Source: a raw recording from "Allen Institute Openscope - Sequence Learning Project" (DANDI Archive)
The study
Head-fixed mice on a running wheel passively watch three 2 s greyscale natural movie clips (A, B, C) while two-photon imaging records four visual cortical areas at two depths each. Random-order sessions come before and after training sessions with the fixed order A-B-C.

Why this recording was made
It is one of many, an unselected excerpt that may be uneventful. It is from a training session (repeats 37-47 of 500; one earlier training session on record), 4 min in. Awake female mouse 688425, 146 days old, Cux2-CreERT2;Camk2a-tTA;Ai93(TITL-GCaMP6f); lateromedial visual cortex (LM), 175 µm deep. GCaMP6f in upper-layer excitatory neurons brightens when a cell fires. Left: fluorescence. Right: same field as dF/F against each pixel's clip median, black 0% to white +60%, so decreases are not shown; flickering speckle is noise. 142 frames, 0-59.32 s, about 0.42 s apart, each averaging 4 raw frames; motion-corrected, smoothed, fixed contrast; 1.19 µm pixels. Clips run back to back: C 0.8 s, A 2.8, B 4.8, C 6.8, A 8.8, and so on about every 2 s to B 58.9. Mean running speed is 0 cm/s until 9 s, then 5-25 cm/s.

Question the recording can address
Does activity of LM neurons change over time, and is any change related to the clips, their order or running?

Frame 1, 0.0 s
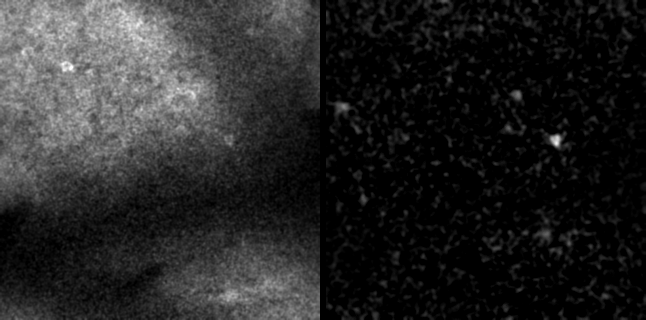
Layer 2/3 excitatory neurons of area LM receive visual drive largely from V1, along with local recurrent input, inhibition and state signals that change with arousal and running. When one fires, calcium enters through voltage-gated channels and binds GCaMP6f. Brightness then rises within tens to hundreds of milliseconds and decays over several hundred, so each frame reports recent spiking rather than single spikes. In mouse cortex generally, upper-layer firing is sparse, with different small groups of cells responding to different moments of a scene. The experiment asks whether these responses follow clip content, come to reflect the repeated A-B-C order, or shift with running, which starts here only after 9 s.

The mouse is now still and, by the fixed order, near the middle of clip B. The network is mostly quiet: one soma beside the dark band is clearly above its own median, a few others are weakly raised, and most of the tissue stays at noise level. The ring-shaped neuron in the brighter tissue shows cytoplasmic GCaMP around a dim nucleus, but no comparable dF/F rise, so its brightness is mainly resting fluorescence. The dark bands are probably shadows of overlying surface vessels, which would hide activity rather than show silence. One frame cannot tie the active cell to clip B.

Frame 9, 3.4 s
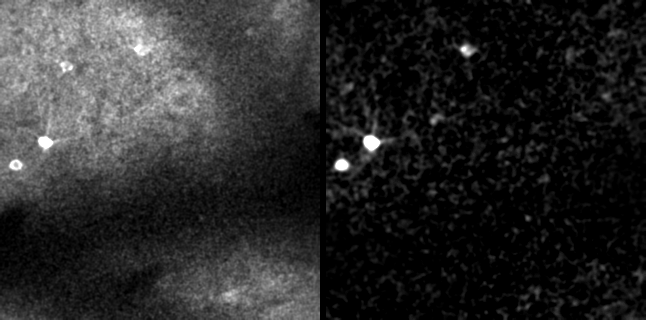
Activity passes between small groups of neurons rather than rising across the population. The soma beside the dark band peaks late in clip B and is back near baseline by 1.3 s. As C begins, a cell across the band becomes bright at 0.8 s and then fades within about a second. During late clip C, two other cells flare at 2.1 s, one of them a crescent-shaped close neighbour of the ring-shaped neuron, and have faded by 2.9 s.

Around the start of clip A, two further neurons light up. One is already fading by 3.4 s, while the other becomes intensely bright. Its proximal dendrites now show too, probably because a burst of spikes back-propagated into them and opened calcium channels. A close neighbour, with GCaMP excluded from its nucleus, and a more distant soma also rise by 3.4 s, about 0.6 s into A, while the rest stays near noise.

The mouse is still, so running cannot explain this turnover. Changing clip content could, but so could spontaneous bursting; the 2.9 s signals may even have begun before A. Recurrence on later A clips would support a visual response. The ring-shaped neuron stays steady, consistent with resting fluorescence.

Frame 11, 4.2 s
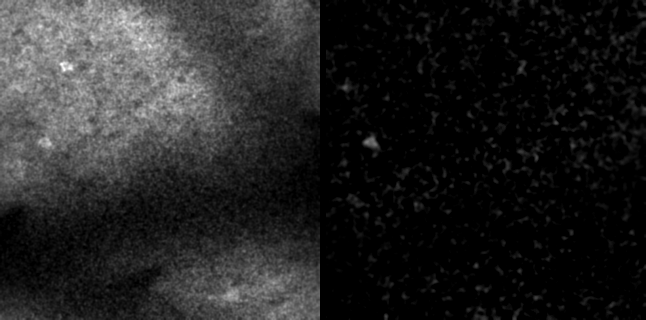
The early-clip-A burst ends, and the imaged population falls nearly quiet by 1.4 s into A, with no new neuron clearly taking over. The most active cell still glows strongly at 3.8 s but keeps only a faint somatic signal at 4.2 s. Its neighbour and the distant soma have largely faded by 3.8 s. Such a fast fall suggests that spiking stopped or dropped sharply soon after 3.4 s, leaving pumps and buffers to clear calcium while GCaMP6f releases it. The first cell's longer tail could reflect a larger calcium load or a few later spikes.

Its dendrites drop out before its soma, probably because thin processes clear calcium quickly and their weaker signal soon sinks into noise. The diffuse dF/F across the brighter tissue also thins after 3.4 s, hinting that neuropil activity was briefly raised too, though a small focus shift could contribute. With the mouse still, a transient response to early A content remains plausible, as does a spontaneous event.

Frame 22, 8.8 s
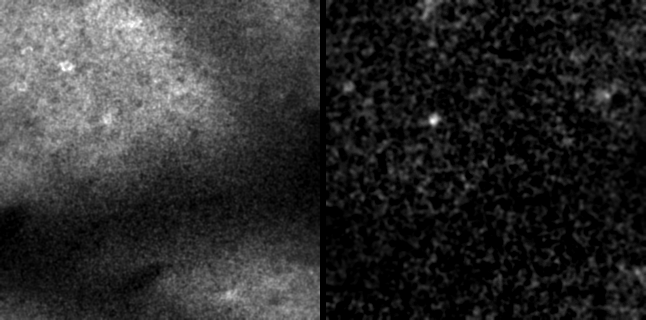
Activity again passes from one small group of neurons to the next, with a nearly silent gap. A soma beyond the dark band is already bright at 4.6 s, late in A, and has faded by 5.5 s, so B cannot have started its firing. At 5.5 s, 0.7 s into B, a soma at the edge of the brighter tissue flares for a single frame. The band-side soma that was active late in B at the start then fires again in the same place. It rises by 5.9 s, peaks 1.5 s into B and is still decaying at 6.7 s, a first hint of locking to B, though two repeats are few. The cell at the far edge of the band that fired as C began at 0.8 s also repeats: it rises at the end of B, peaks 0.4 s into C and is gone by 7.6 s. No late-C flare like that at 2.1 s appears.

At 8.8 s another soma lights up while fluorescence rises diffusely by about 5%, too close to A's onset to credit A. Arousal before running could recruit neuropil, but a paired bright patch and dark hole, with extra ring-shaped cells appearing, suggests brain movement contributes.

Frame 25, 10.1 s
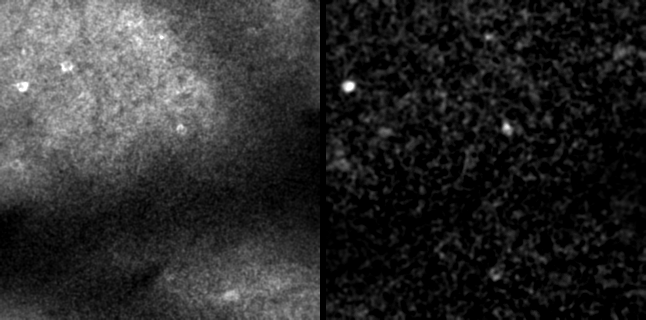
Several small groups of neurons fire in quick succession as clip A plays and the mouse starts to run. The soma active at 8.8 s has nearly faded by 9.3 s, when two nearby cells flare together about 0.5 s into A, one with a clear GCaMP-free nucleus. Both have lost most of their signal one frame later, suggesting short bursts that ended quickly. Two cells across the dark band then rise at 9.7 s. By 10.1 s a soma that had been weakly raised fires strongly, joined by one at the edge of the brighter tissue.

The 9.3 s pair lie where the two neighbours were active at 3.4 s, so they repeat at nearly the same point in A, which favours a visual response that does not need running. The late firing differs from the near-silence 1.4 s into the earlier A. Running onset could have raised excitability, but ordinary trial-to-trial variability would also fit. Diffuse fluorescence stays about 5% above its resting level from 8.8 to 10.1 s, so arousal may be raising neuropil activity, though a slight focus shift could do the same. The bright-dark pair has gone, supporting transient movement at 8.8 s.

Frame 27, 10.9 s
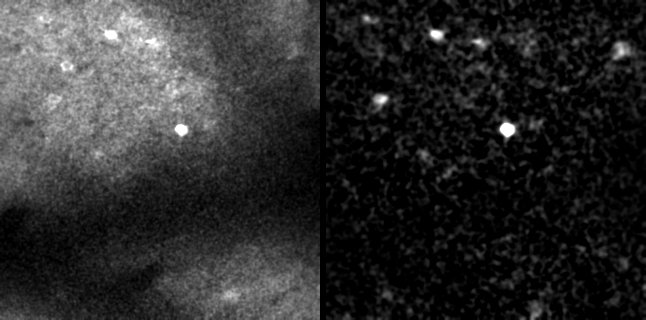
A new group of neurons lights up as clip A gives way to B, while late-A activity dies away. The strongly active soma of 10.1 s is at noise level one frame later, so its burst probably ended abruptly. A cell across the dark band persists to 10.5 s and then fades.

The soma at the edge of the brighter tissue instead climbs over three frames to intense brightness, as repeated spikes would produce if calcium entered faster than it was cleared. Its rise began in A, so B's onset cannot have started it; late-A content, running-related drive or spontaneous bursting all fit. Anticipation of B would need the same ramp on later A-to-B transitions.

Several other somata appear only at 10.9 s, very soon after B's nominal start for a visual response. Running may have raised their excitability, or shifted focus slightly, although the steady ring-shaped neuron remains visible.

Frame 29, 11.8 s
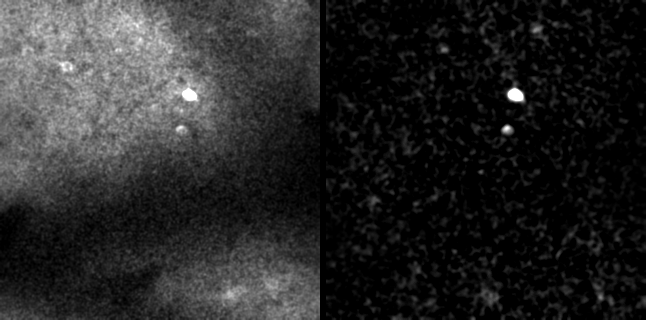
Activity narrows to one strongly firing neuron during the first second of B, while the group active at B's onset drops out. This neuron, close to the edge cell of the last note, is at noise level at 10.9 s, intense by 11.4 s (about 0.6 s into B) with a short proximal process showing, and still intense at 11.8 s, so spiking probably continues. Its delay suits a visual response to B, unlike the edge cell, which stays bright to 11.4 s and then decays.

Among the onset group, one soma persists to 11.4 s and is nearly gone at 11.8 s, whereas others fade within a frame, consistent with brief bursts. This decline while the mouse runs argues against a sustained, population-wide boost in excitability, though running could still act on selected cells.

The neuron sits where a soma flared briefly 0.7 s into the previous B, at 5.5 s, so it has now fired at the same point of two successive B clips, more strongly and for longer this time. It is not the band-side cell that fired late in the earlier B clips, which lies about 70 µm away and stays silent here.

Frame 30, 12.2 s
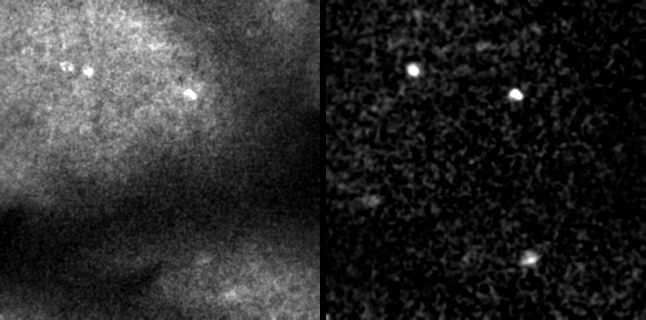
Firing passes to new cells late in B as the early-B response winds down. The dominant neuron is still well above its median 1.4 s into B, but its bright area has shrunk and its short process is no longer distinct. Its spiking has therefore probably slowed or stopped, with calcium clearance now catching up. The edge cell, already fading, is back at noise level.

A soma next to the ring-shaped neuron goes from noise to strong dF/F in one frame, so a brief burst probably began after 11.8 s. The ring-shaped cell shows no matching rise, which argues against a focus shift and against activity spreading to all neighbours. A cell across the dark band also rises, more weakly.

Late-B content could drive these two, more than a second after onset, but so could spontaneous bursts. Running continues without population-wide recruitment. Recurrence at this point in later B clips would separate these explanations.

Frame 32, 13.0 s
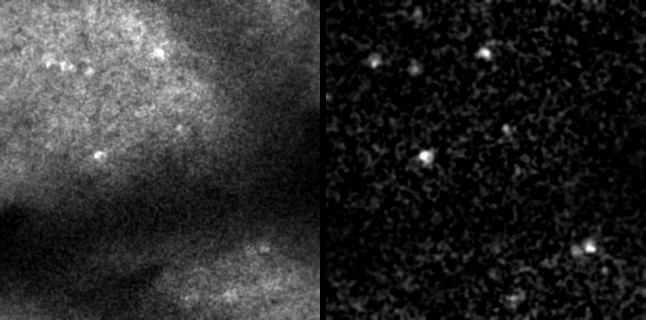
The late-B group shuts down, and a different set of neurons lights up together as clip C begins. The dominant B neuron is almost at noise by 12.6 s. That steep drop fits ended spiking, though slight focus movement during running may have hastened it. The soma beside the ring-shaped cell remains strong at 12.6 s and is weak by 13.0 s, a more gradual decay after a brief burst, while the cell across the band fades in the same period.

At 13.0 s, about 0.2 s into C, a soma at the dark band's margin and one near the upper edge of the brighter tissue become bright, with a close pair across the band and a weaker cell on the ring-shaped neuron's other side. Their scattered positions favour a shared input over local spread. As at 10.9 s, recruitment clusters near a clip change, which could be a fast response to the abrupt scene switch, late-B drive or chance. The neuropil stays flat, so recruitment remains sparse during running.

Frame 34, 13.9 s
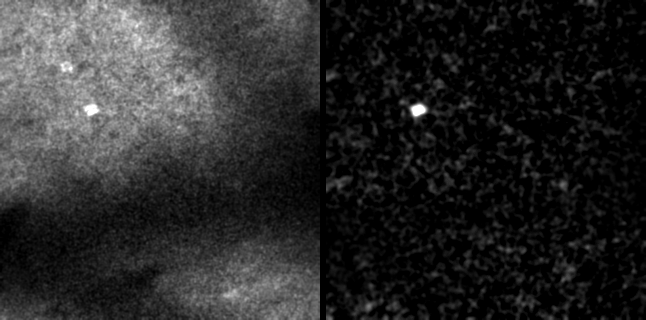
The group of neurons active at C's onset mostly shuts down within about half a second, and by 1.1 s into C firing has narrowed to one intense neuron. The dark-band-margin soma, the upper-edge soma and the close pair are nearly at noise by 13.5 s, so their bursts were brief. The soma on the ring-shaped neuron's other side, weak at C's onset, instead peaks at 13.5 s before vanishing, so it started with the group but fired longer. The late-B soma beside the ring has already faded. Two cells, one in the dark band and one beyond the brighter tissue, also flare at 13.5 s, but only the first leaves a trace.

The dominant soma rises from noise in a single frame, without visible dendrites or raised neuropil. Its delay suits a response to C, but the matching point of the previous C, before running, was quiet. A response there would therefore have to be unreliable or running-dependent; a spontaneous burst is equally possible.

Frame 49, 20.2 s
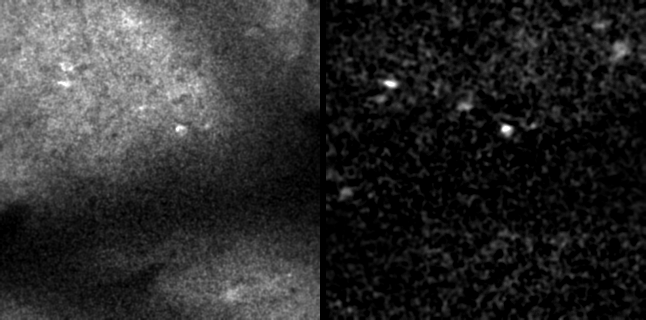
Firing keeps passing between small groups of neurons as the mouse runs, and several cells repeat at their earlier clip moments. The crescent-shaped neighbour of the ring fires 1.5 s into C (14.3 s), in the same place as late in C at 2.1 s, while the dominant C neuron fades. At 15.1 s, 0.3 s into A, one cell beyond the dark band is intense, two at its margin are moderately active, and a thin process, probably a dendrite, is visible near the upper edge. This group is gone by 16.0 s, and two other somata rise late in A (16.8 s).

The upper-edge soma that fired as B began at 10.9 s fires again 0.3 s into this B (17.2 s), whereas the neuron dominant early in that B is only weakly raised. At 18.1 s, 1.3 s into B, the band-side soma fires strongly with a thin lit neurite. It has now fired late in three of four B clips, missing the one at 10.8 s. By contrast, the edge soma active at 16.8 s reappears at 20.2 s, late in C, so it is not tied to one clip moment.

At 19.4 s the population is nearly silent despite running. At 20.2 s the ring's crescent-shaped neighbour fires again 1.3 s into C, with unchanged place and shape, so movement is an unlikely cause.

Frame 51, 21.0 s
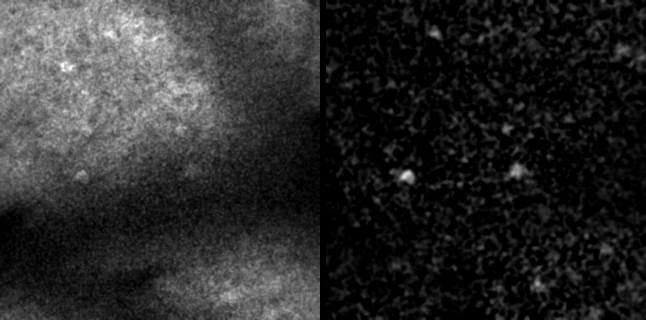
Firing passes through three small groups of neurons as clip C gives way to A. The crescent-shaped soma beside the ring stays intense to 20.6 s, 1.8 s into C, then falls close to noise by 21.0 s. The ring-shaped cell is sharply outlined at 20.6 s, so its neighbour's signal is real calcium entry rather than movement. The edge soma, strong at 20.2 s, loses most of its signal within one frame. Many cells here fall as fast, so its spiking probably just stopped.

Several cells across the dark band flare at 20.6 s, and only weak traces remain at 21.0 s, consistent with brief bursts late in C. Two of them were also raised late in the previous C (14.7 s), which hints at late-C drive.

At 21.0 s, about 0.2 s into A, two somata at the band's margin rise moderately. They are in the same places as the margin pair active 0.3 s into the previous A, so they are candidates for locking to the C-to-A transition, although late-C drive remains possible. Recruitment stays sparse during running.

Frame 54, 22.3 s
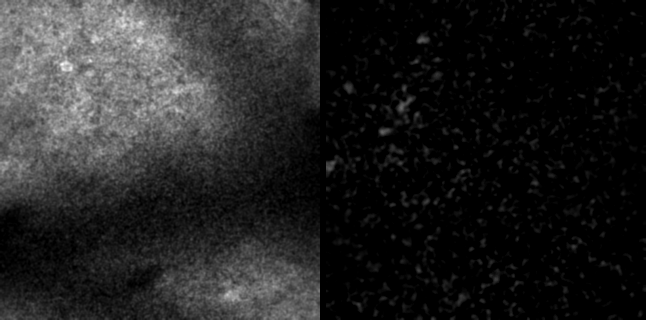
The margin pair stops firing and two other neurons take over briefly, before the network goes nearly quiet late in clip A. One margin soma is at noise by 21.5 s; the other is still bright then, 0.7 s into A, and nearly gone by 21.9 s, so its burst probably lasted longer or loaded more calcium.

A soma in the brighter tissue, beyond the ring-shaped neuron, is weakly raised at 21.5 s, peaks at 21.9 s and leaves a faint trace at 22.3 s. This rise and decay looks like a real calcium transient. It lies where a soma fired strongly at 10.1 s, 1.3 s into that A, so its delay and its recurrence suit a response to A that varies in strength. A cell across the dark band, with a GCaMP-free nucleus, appears only at 21.9 s.

The near-silence 1.5 s into A resembles that at 4.2 s, when the mouse was still, but not the strong firing at 10.1 s. The background dF/F also thins throughout, so lower neuropil activity or a slight focus shift may contribute. Again, running does not keep the population active.

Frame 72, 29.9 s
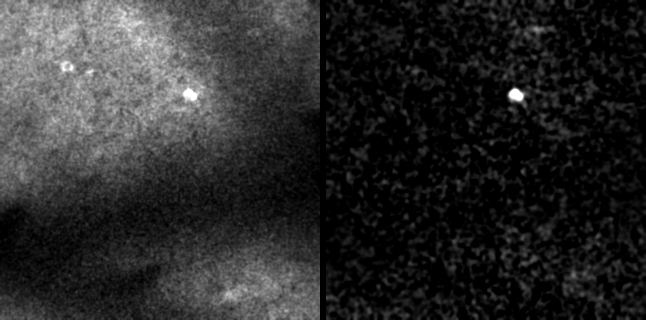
Neurons now repeat their clip-timed firing clearly. The soma at the edge of the brighter tissue fires intensely 0.8 s into B at 23.6 s, stays at noise through C and A, then fires in the same place from 0.6 to 1.5 s into the next B. It is the dominant neuron of 11.4-11.8 s. The same part of B probably delivers strong visual drive to it on each showing. In a fixed order, B content and position after A cannot be separated.

Other cells repeat around it. The upper-edge soma fires 0.2 s into B (23.1 s), as at 10.9 and 17.2 s, and the late-B soma beside the ring returns at 24.0-24.8 s, as at 12.2 s. The ring's crescent-shaped neighbour fires late in C (26.1-26.5 s) with the same outline as before, so smearing by movement is unlikely. From 26.9 to 27.3 s, early in A, the margin pair and the cell beyond the band fire, as at 15.1 s. Late A is again nearly silent at 28.6 s. This selective turnover during running suggests visual timing shapes firing more than running alone.

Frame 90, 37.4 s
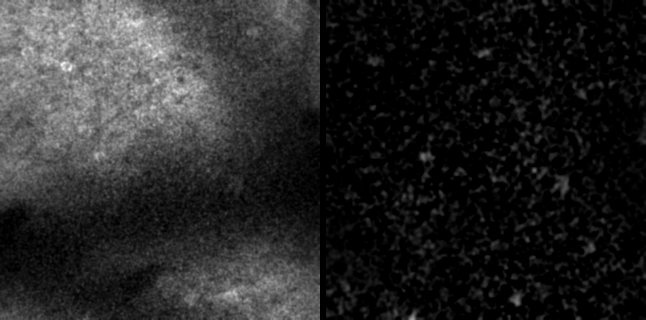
The B neuron and a whole group of cells around the B-to-C change now repeat together. The soma at the edge of the brighter tissue is intense from 35.3 to 36.2 s, 0.4-1.3 s into B, in the same place as in earlier B clips, and stays near noise through C and A. Its crescent at 36.2 s, around a dim nucleus, is the end of that burst rather than a smaller response.

Late-C drive also recurs: the ring's crescent-shaped neighbour fires 1.6 s into C (32.4 s). Early in A (33.2 s) the margin pair and the intense cell beyond the band fire again.

At 31.1 s, 0.3 s into C, a second band-margin soma, about 30 µm from one of the A-onset pair, fires with an upper-edge soma and two cells across the band. The same combination fired at C's onset at 13.0 s and returns at 37.0 s, which points to shared visual drive rather than chance. The upper-edge soma is already raised late in B, so late-B content may start it. This margin soma also fires as B begins (34.9 s), so it is not clip-specific. By 37.4 s, 0.6 s into C, only faint signals remain, as at 19.4 s. Content and order remain inseparable.

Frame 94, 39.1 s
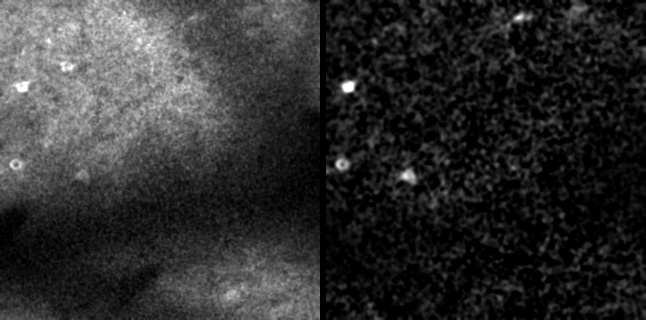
Neurons fire in a relay through late C, and a larger group is then recruited as A begins. A soma on one side of the ring-shaped neuron flares at 37.9 s, 1.1 s into C, and is weaker by 38.3 s. The crescent-shaped neighbour, which is the cell of the earlier late-C flares, rises at 38.3 s and has almost faded by 38.7 s. Its response is weaker than before but comes at its usual time, supporting late-C drive. Cells across the dark band light up at 38.7 s, where they also fired late in earlier C clips.

By 39.1 s, 0.3 s into A, four scattered somata have risen from noise. The intense one and the one showing cytoplasmic GCaMP around a dim nucleus both fired in earlier A clips. A third is the band-margin soma of earlier A onsets, which is a different cell from the margin soma active at other clip changes. Fast visual drive could recruit them together, probably with some neuropil, since diffuse fluorescence rises by about 5% too. A slight focus shift could add to that rise, though the field keeps its place.

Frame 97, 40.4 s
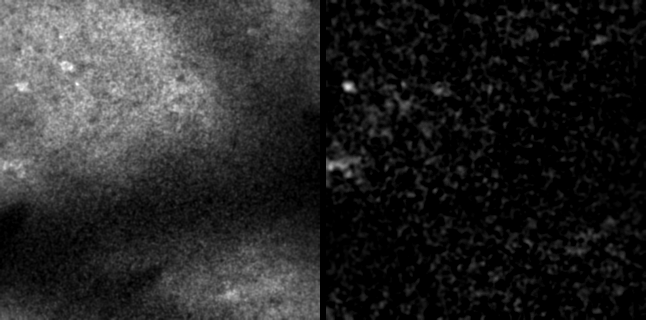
The group recruited as A began breaks up cell by cell, leaving one neuron firing through most of the clip. The soma by the dark band is near noise by 39.5 s, the cell with cytoplasmic GCaMP around a dim nucleus has mostly faded by 40.0 s, and the upper-edge cell peaks at 39.5 s and is gone by 40.4 s. The intense soma stays bright to 40.0 s, 1.2 s into A, and is still well raised at 40.4 s, so repeated spiking probably sustained its calcium before clearance took over. This spread of durations suggests shared input at onset but differing later drive or inhibition. Persistence across frames with the reference ring still visible makes movement a poor explanation for the 39.1 s group.

A soma just beyond the ring's crescent-shaped neighbour flares only at 40.0 s. It is offset from the late-C cell and lit up about 1 s into A at 16.0, 27.8 and 34.1 s as well, so it is probably a separate, A-timed neuron. At 40.4 s an irregular patch appears near the former dim-nucleus cell, perhaps dendrites or a focus shift. Late A is again becoming sparse.

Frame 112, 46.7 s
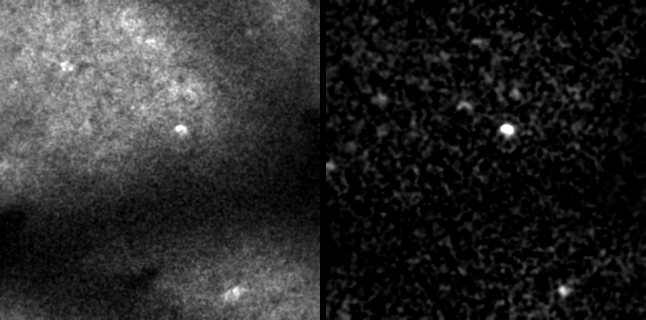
LM neurons go through another B, C and A with many of the same cells, and the interval ends with one intense burst just before the next B. The clip-change margin soma fires late in A (40.8 s) and is still lit as B begins, with a short process showing at 41.2 s, probably a dendrite. The upper-edge soma joins it 0.3 s into B.

The B-locked neuron follows, weakly at 41.2 s and intensely at 41.7-42.1 s, 0.8-1.2 s into B, its sixth consecutive B response since 11.4 s. The late-B soma beside the ring is then moderately active.

At C's onset (42.9 s) the upper-edge soma of the earlier C-onset groups fires strongly, with a few cells joining it at 43.3 s. A cell beyond the brighter tissue fires only in this C. The usual late-C cell is weak. At 45.0-45.4 s the A-onset margin soma and the intense cell across the band recur.

At 46.7 s, the edge soma that rose before B at 10.1 s fires strongly, still within A. Anticipation of B is possible, but late-A drive or a spontaneous burst fits equally, because it was silent before the intervening B clips from 22.9 to 40.9 s.

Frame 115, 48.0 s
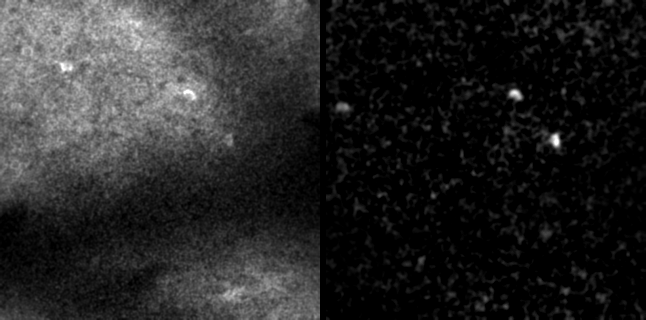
Two neighbouring neurons hand over firing across the A-to-B change. The edge soma stays intense from late A to 47.1 s (0.2 s into B), is weak by 47.5 s and then nearly at noise, so its spiking probably stopped soon after B's onset. The B-locked neuron goes from noise to intense by 47.5 s, 0.6 s into B. At 48.0 s it has dimmed to a crescent of cytoplasmic GCaMP around its nucleus, adding another repeat in the same place.

The sequence repeats that of 10.1-11.8 s with the same two cells. However, the B neuron also fired in the B clips between, where the edge cell was weak or silent. The edge cell is therefore not needed to start the B response, and its own firing is unreliable, so late-A drive, anticipation or spontaneous bursting all remain possible.

The band-side soma rises at 48.0 s, 1.1 s into B, close to its timing in three earlier B clips, although it skipped most of the others. Other somata flare only at 47.1 s, when streaky, diffuse dF/F suggests that movement contributes.

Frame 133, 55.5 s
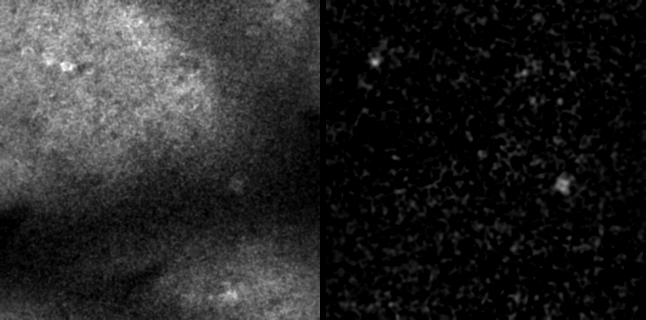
The edge neuron repeats its B response, while other LM neurons change over around it. It stays near noise through C and A, then is intense at 53.4-53.9 s, 0.5-1.0 s into B, and decays by 54.3 s. The late-B soma beside the ring is intense at 54.3 s, as at 12.2 and, less strongly, 42.5 s.

Late C again recruits cells near the ring in order: one side's soma is intense at 50.1 s, 1.2 s into C, then the crescent-shaped neighbour at 50.5 s, 1.6 s into C, while the ring stays sharp. Two cells across the band were intense around C's onset (48.8-49.2 s), one of them repeating 0.8 and 18.9 s. Early A is weak this time: the margin soma and the cell beyond the band rise only moderately at 51.3 s.

The clip-change margin soma and the upper-edge cell fire at 53.0 s, 0.1 s into B, resembling 34.9 s. That is early for B-driven calcium, although each frame averages about 0.4 s, so late-A drive, anticipation and fast B drive all remain possible. Four cells of the C-onset group fire again at 55.1 s, and by 55.5 s, 0.6 s into C, only two moderate somata remain.

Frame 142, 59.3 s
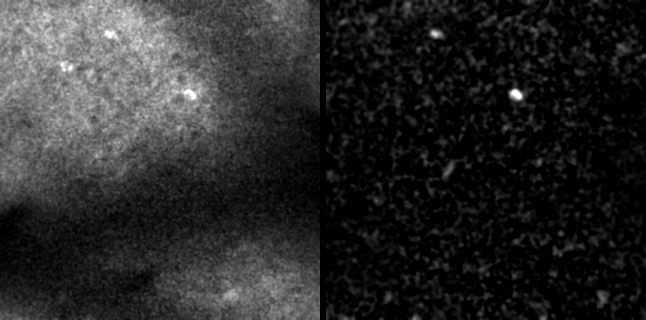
LM neurons pass through one more C-A-B cycle, and several clip-timed responses recur. The ring's crescent-shaped neighbour fires intensely 1.5 s into C (56.4 s) and has mostly faded a frame later, in the same place as in earlier C clips.

A cell at the far side of the brighter tissue is raised by 56.8 s, close to A's onset, and intense by 58.1 s. It also fired strongly in the A clips at 10.1 and 39.1 s, so A content probably drives its later burst even if its first rise came too early. Two neighbours near the dark band, one with a GCaMP-free nucleus, burst 0.3 s into A and are fading by 58.1 s. They are the pair active together at 3.4 and 9.3 s.

At 58.9 s, as B begins, the edge soma that also fired near B's onset at 10.9 and 47.1 s is active. It gives way to the B-locked neuron, which goes from noise to intense 0.4 s into B, as early as at 35.3 s, and in the same place. The upper-edge soma fires with it.

Overall, sparse, changing groups that recur at their own clip moments fit visual timing better than running. The fixed order leaves B content and learned sequence inseparable here.

